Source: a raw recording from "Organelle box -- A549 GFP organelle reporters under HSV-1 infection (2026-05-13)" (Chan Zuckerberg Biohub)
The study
Live A549 human lung adenocarcinoma cells, each well carrying one GFP-tagged organelle marker, are filmed uninfected or with mCherry-tagged herpes simplex virus 1 (HSV-1) at MOI 3. The collection pairs organelle reporters with label-free phase, virus and DNA signals.

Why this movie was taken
It is one of 15 infected fields of the COG8 marker in well C3; 9 uninfected fields come from well D3. It was not chosen for what it shows. Top left: GFP-COG8 (Golgi marker), the archive's maximum projection, which may not span the full cell depth. Top right: label-free phase, reconstructed from brightfield. Bottom left: viral mCherry, which fills infected cells. Bottom right: Hoechst (DNA). The last three are single planes. Spinning-disk confocal, 0.352 µm per pixel. Eight frames at 0, 3, 6, 9, 12, 15, 18 and 21 h after virus addition; cells can move, divide or detach unseen between frames. Contrast is fixed, with gamma 0.7 for fluorescence; the brightest parts can saturate. Bleaching, drift and focus are uncorrected. Fields of one well may overlap and are not independent replicates.

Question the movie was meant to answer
Over 21 h after virus addition, do the COG8 signal, cell shape, viral mCherry and nuclear DNA stain change, and if so when and in which cells?

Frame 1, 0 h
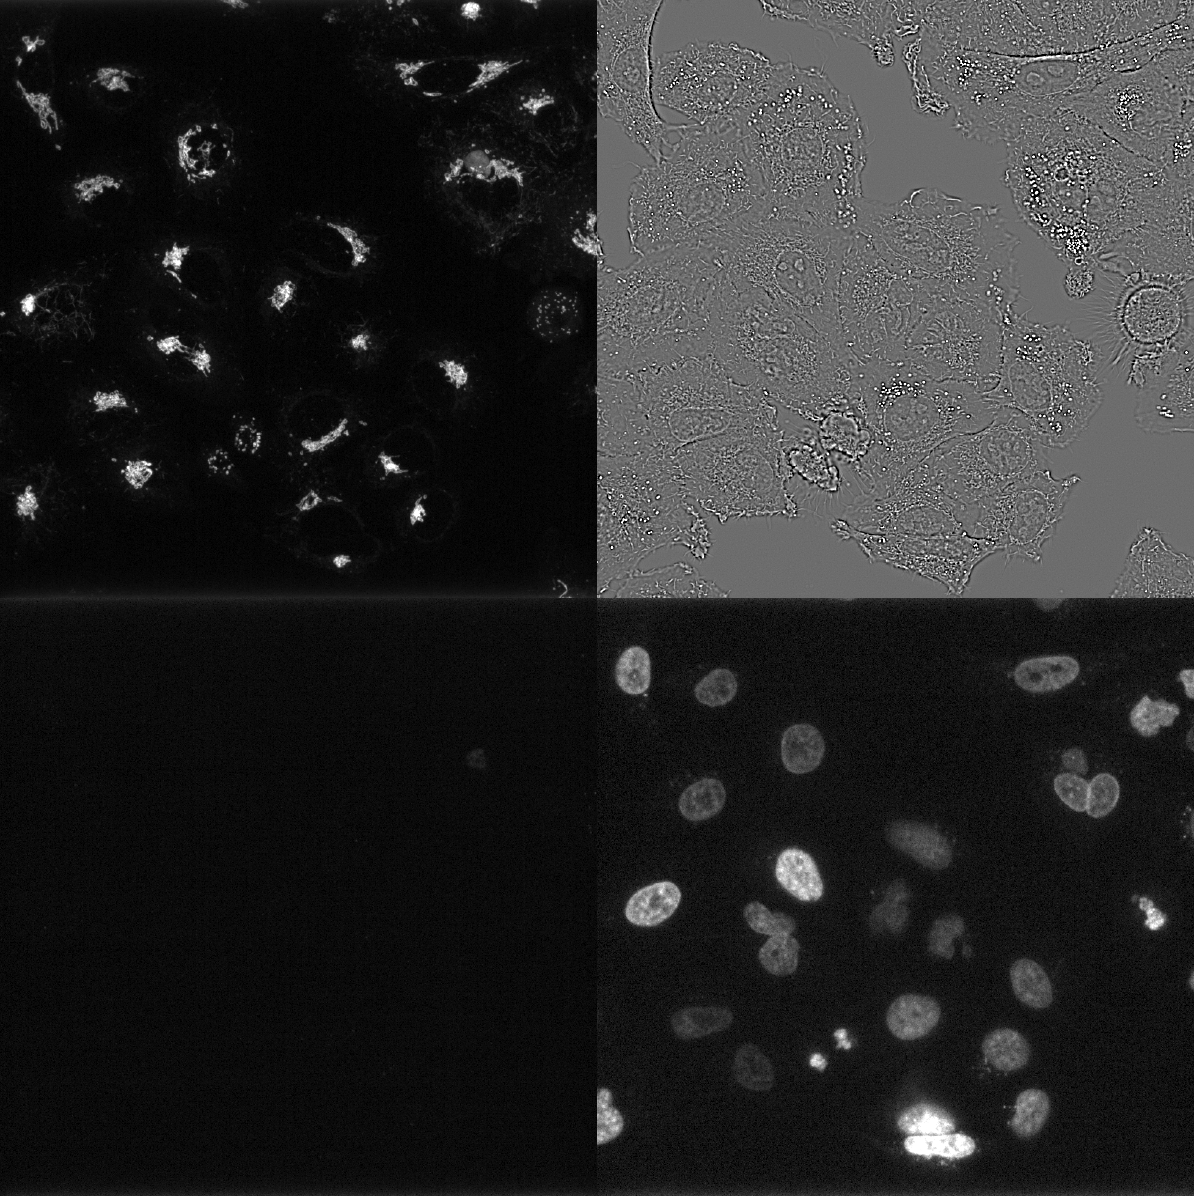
These A549 cells are about to have their Golgi and nuclei challenged by HSV-1. COG8 belongs to the COG complex, which tethers vesicles recycling enzymes between Golgi cisternae, so GFP-COG8 reports where that machinery sits. From other work, HSV-1 capsids travel along microtubules to the nucleus, where viral DNA replicates and displaces host chromatin; new particles later acquire envelopes and glycoproteins from trans-Golgi and endosomal membranes, and the Golgi often fragments. The movie can test when such changes appear relative to viral mCherry.

At 0 h the cells look essentially uninfected. No cell is filled with mCherry, as expected before viral gene expression. One faint body beside the paired nuclei of an apparently binucleate cell also shows in the GFP and Hoechst channels, so it is probably autofluorescent or engulfed material. Most cells are flat and spread, with COG8 in compact ribbons beside or curved around smooth, oval nuclei, though a few nuclei are lobed.

The cells are still cycling: a rounded cell on retraction fibres has condensed chromosomes and COG8 dispersed into puncta, and two small neighbours with compact DNA and punctate COG8 are probably new daughters. Mitosis therefore scatters the Golgi too, so scattered COG8 alone will not prove infection.

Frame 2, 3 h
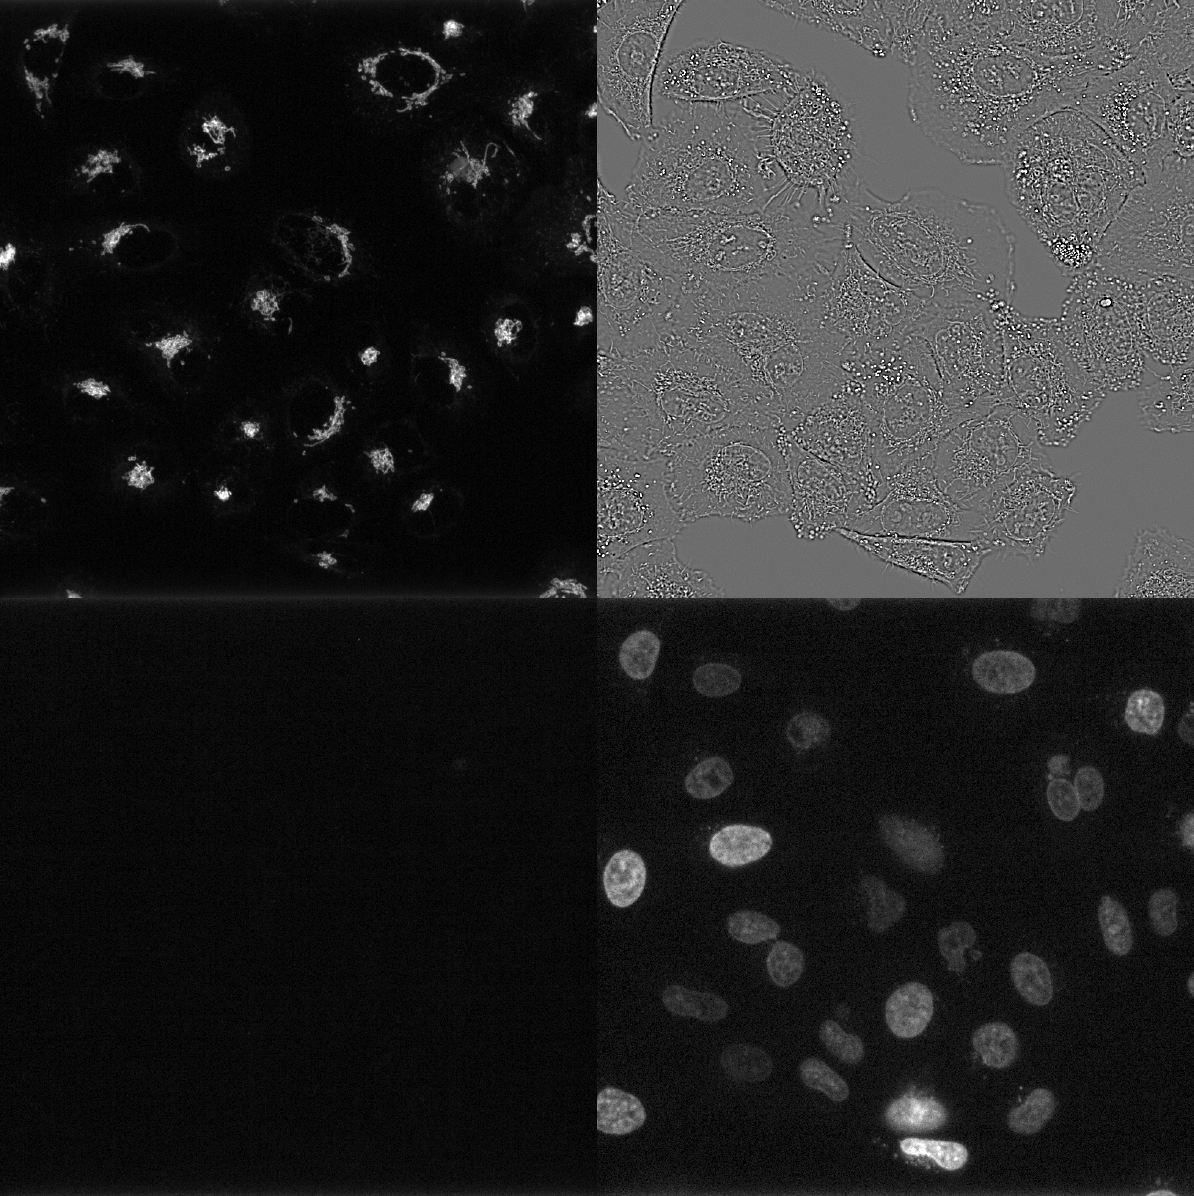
The cells have finished dividing and rebuilt their Golgi, with no sign yet of viral gene expression. The two small daughters have flattened and their chromatin has decondensed into elongated nuclei, while their COG8 puncta have gathered into one compact cluster each; this supports the earlier reading that they were new daughters. The rounded mitotic cell has been replaced by two spread cells with interphase nuclei and compact COG8, most simply its progeny. After mitosis, Golgi fragments are known to be carried along microtubules toward the centrosome and fuse, so this dispersal was reversible.

Other cells are changing shape. Near the top, a cell has spread and its two-sided COG8 now encircles the nucleus. A neighbour has pulled in, leaving retraction fibres, and the binucleate cell has contracted, with thin tubules extending from its COG8 cluster. Early infection could contribute, but so could ordinary motility, and mCherry fills no cell. Modest Hoechst dimming in several nuclei may reflect bleaching or focus.

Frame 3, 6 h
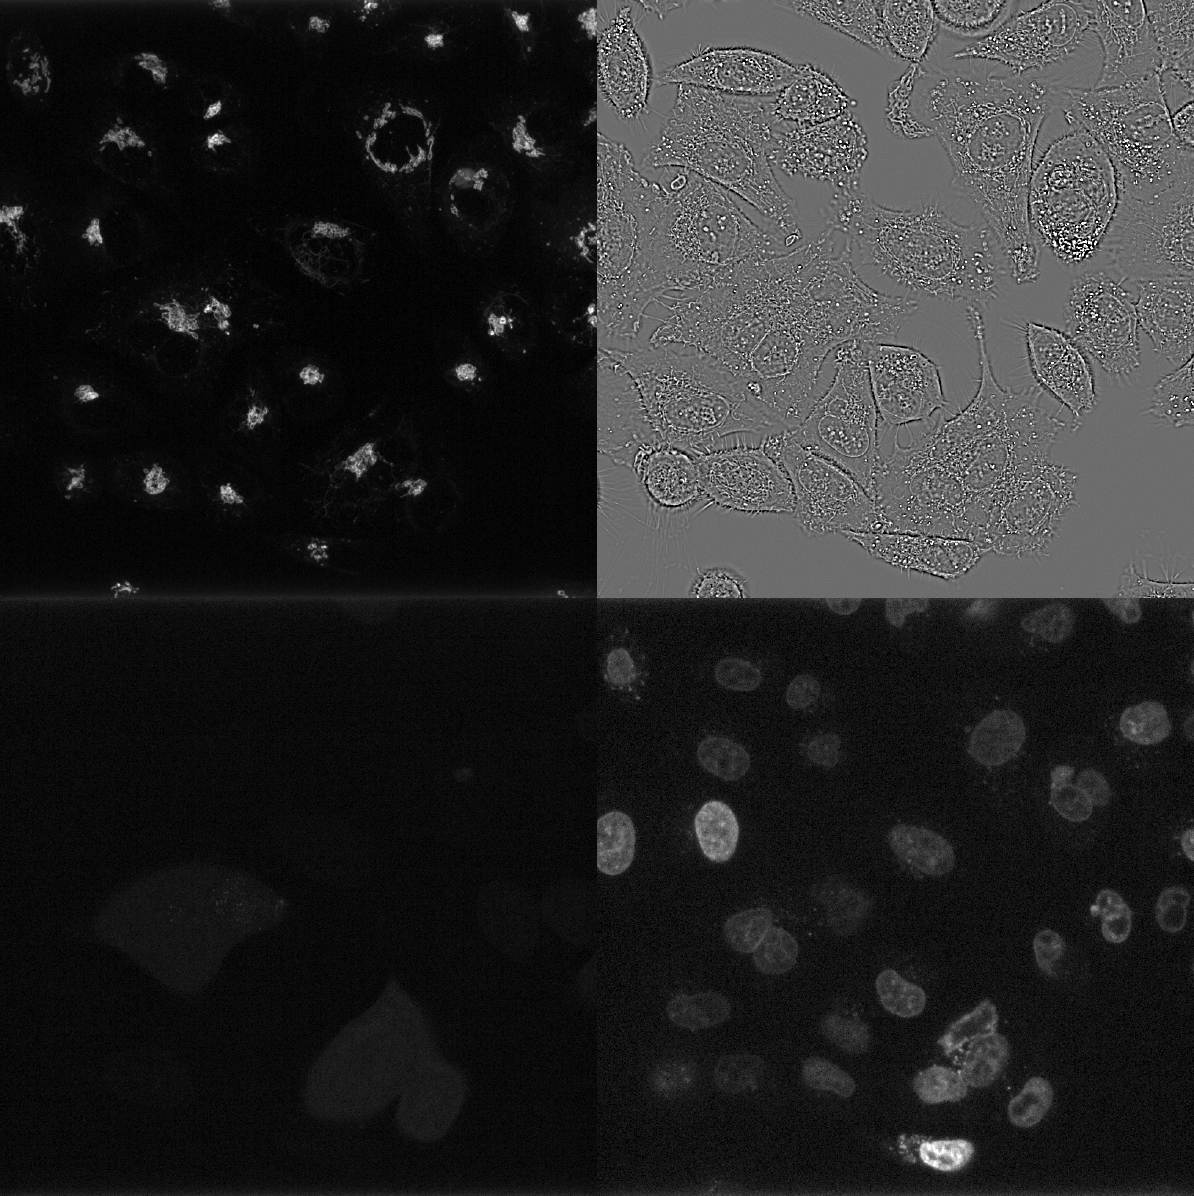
Viral gene expression has become visible, first in two groups of cells: diffuse mCherry fills a broad, flat area in the middle of the field and another lower down. A few other cells are barely above background, so onset is uneven despite MOI 3.

The infected cells are probably fusing. The middle area encloses two touching nuclei and a third faint one whose cell lay separately at 3 h, and their COG8 clusters now sit side by side. In the lower area, three nuclei crowd around one large COG8 mass, within a continuous mCherry outline. HSV-1 glycoproteins can drive such fusion, though overlapping cells could look similar at this spacing.

That COG8 mass extends thin tubules but has not scattered. A cell without clear mCherry also has COG8 threads around its nucleus, so tubulation is not yet an infection signature. One crowded nucleus is crumpled with Hoechst concentrated at its edge, consistent with chromatin displaced by viral replication, or with compression. Elsewhere, several mCherry-negative cells have contracted, leaving wider gaps; COG8 mostly remains compact.

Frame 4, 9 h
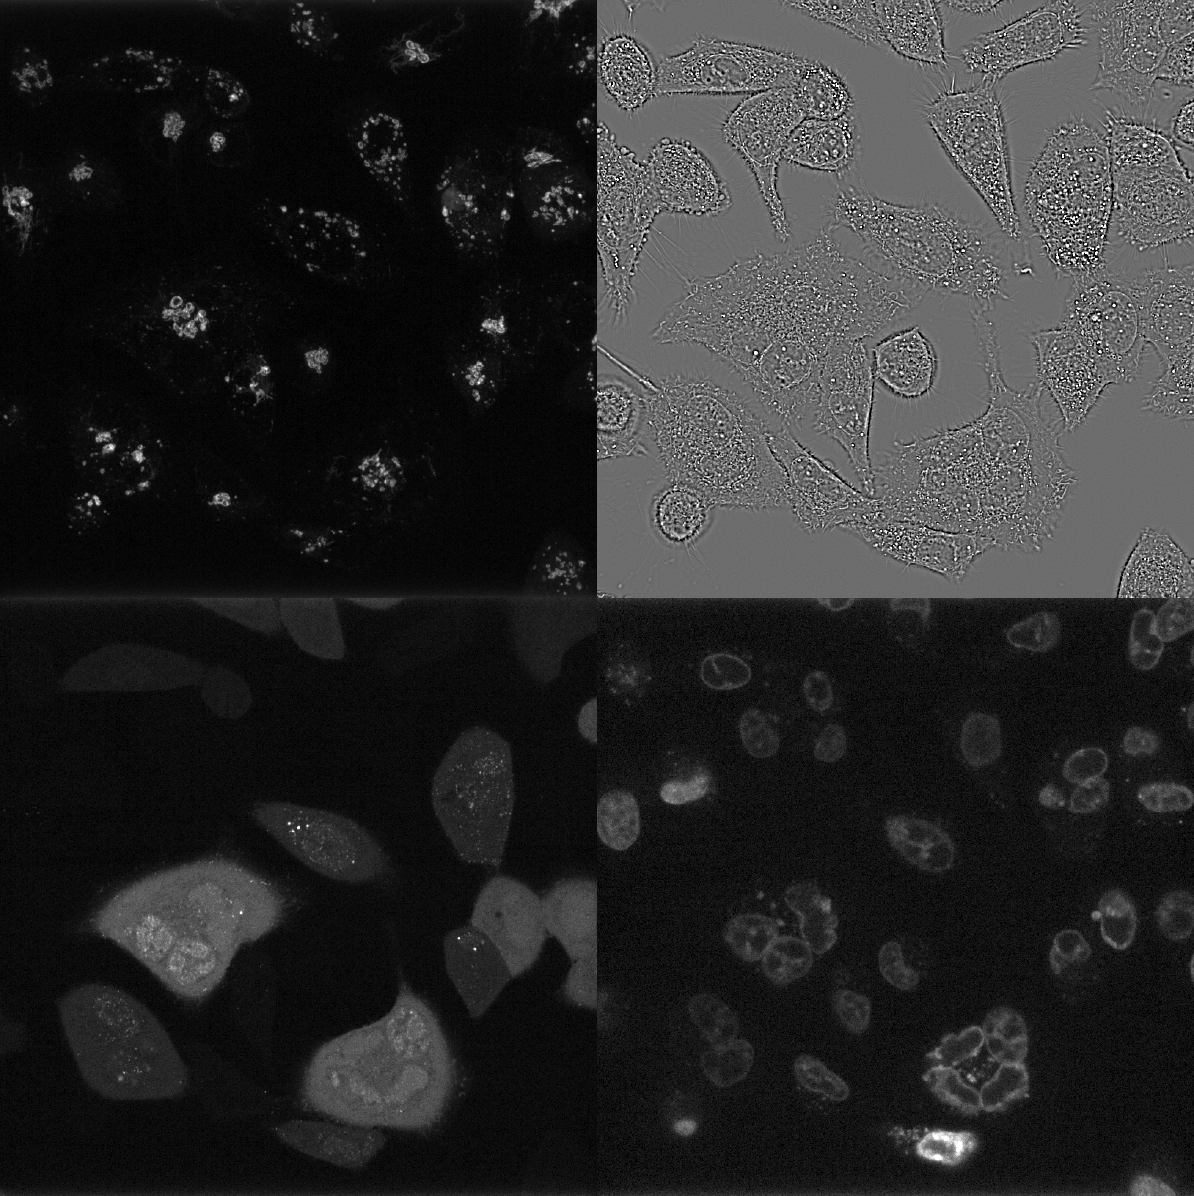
Viral expression is now detectable in most cells and infection is remodelling both nuclei and Golgi. The two multinucleate bodies have brightened most in mCherry, which also forms mottled patches in their nuclei while Hoechst is pushed into rims and strands. Viral replication compartments probably occupy the cleared interior. Many cells with weaker mCherry have rimmed nuclei too.

Fusion is now better supported: the lower body's separate lobe has merged into a smooth outline with about four nuclei in a rosette around a central COG8 mass, and the third nucleus has joined the middle pair.

COG8 ribbons and tubules have broken into round puncta and small rings in many infected cells, probably fragmented, swollen cisternae. Several spread or contracted mCherry-negative cells keep compact COG8, linking dispersal to infection rather than culture time. The match is imperfect: a contracted cell near the top has scattered COG8 and a smooth nucleus without mCherry above background, whereas some brighter cells retain clusters.

Contraction has continued, raising the cell-free area from about 20 to 28%. Uninfected fields close their gaps over this time, so retraction is probably part of infection even where mCherry is not yet detectable.

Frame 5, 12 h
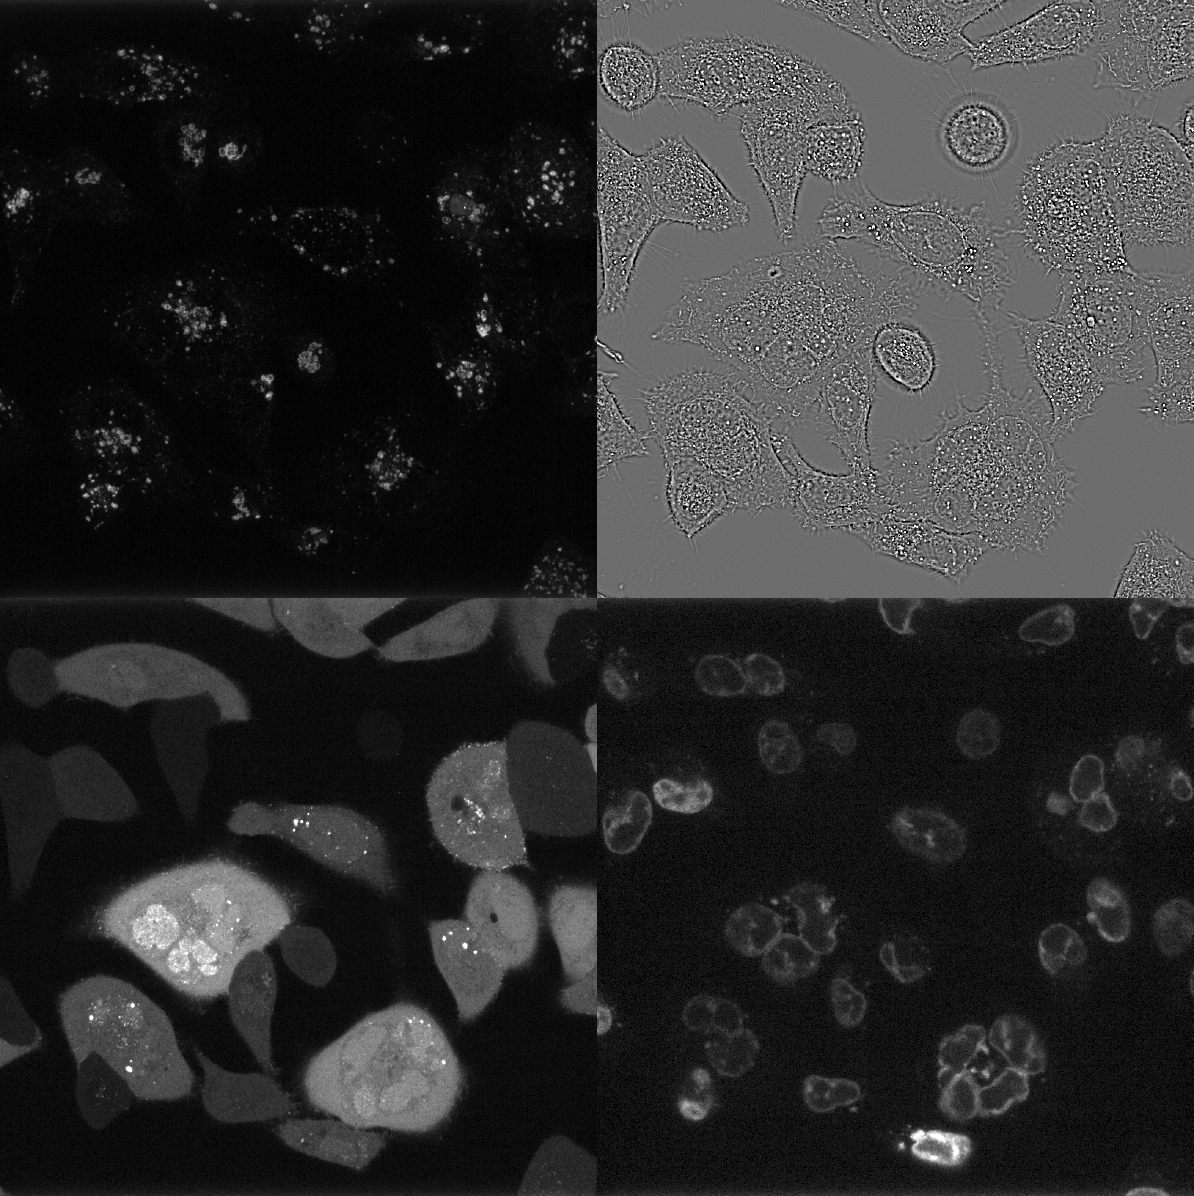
Viral gene expression is now detectable in nearly every cell, but the cells remain at different stages. Several cells that were mCherry-negative at 9 h, including the contracted one beside the middle syncytium, now carry weak mCherry, so they were probably infected but late. That cell still holds compact COG8, suggesting Golgi breakup follows infection stage rather than merely exposure to virus.

In the middle syncytium, mCherry has intensified into granular lobes nearly filling two nuclei, probably expanding replication compartments; the third nucleus lags despite the shared cytoplasm. Its COG8 rings have broken into smaller, wider-spread puncta. The lower syncytium has become rounder, its extension drawn out into a thin strand, and its COG8 tubules have given way to puncta.

The binucleate cell has gained mCherry puncta beside its COG8 cluster and along its edge. These could be viral assembly and export sites, but the puncta alone cannot show that.

Shape change is not one-way. The contracted cell near the top has rounded and nearly lost COG8 signal, with only faint mCherry and a smooth nucleus; loss of the reporter or displacement from the imaged depth could explain this. Meanwhile the rounded cell at the lower left and the binucleate cell have begun to flatten again, so early contraction need not lead to detachment.

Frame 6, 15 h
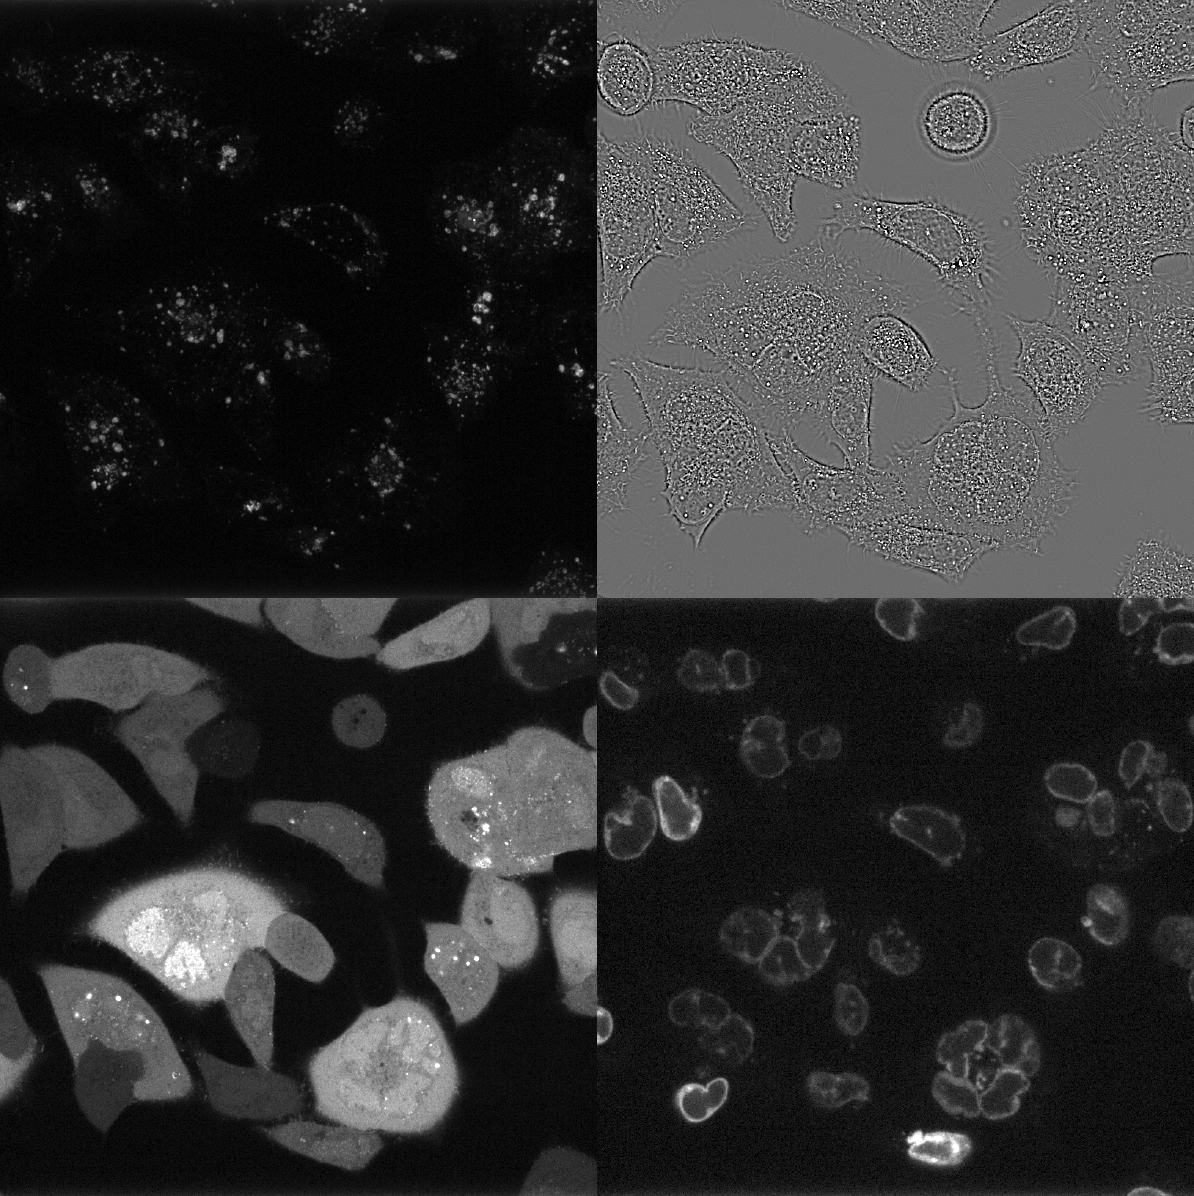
Late-onset cells are catching up, most strikingly the binucleate cell's dim neighbour, whose mCherry has risen more than fourfold since 12 h and now nearly matches the binucleate cell. Their shared border has also disappeared in phase, so fusion is possible. Yet the binucleate cell has itself brightened by more than half instead of being diluted, which favours expression by the neighbour. Both cells have flattened since 9 h, which could itself hide a border. Some mCherry puncta lie along their contact, and their COG8 clusters remain separate, so mixing of the two cytoplasms is unproven.

Other cells advance without obvious fusion. The contracted cell beside the middle syncytium brightens yet keeps a sharp border, and its compact COG8 loosens into puncta; a tapered cell near the top does the same, while its nearly mCherry-negative neighbour keeps compact COG8. This strengthens the link between Golgi breakup and infection stage.

The rounded cell gains mCherry and its COG8 reappears as scattered puncta, so the 12 h disappearance was probably displacement from the imaged depth, not reporter loss.

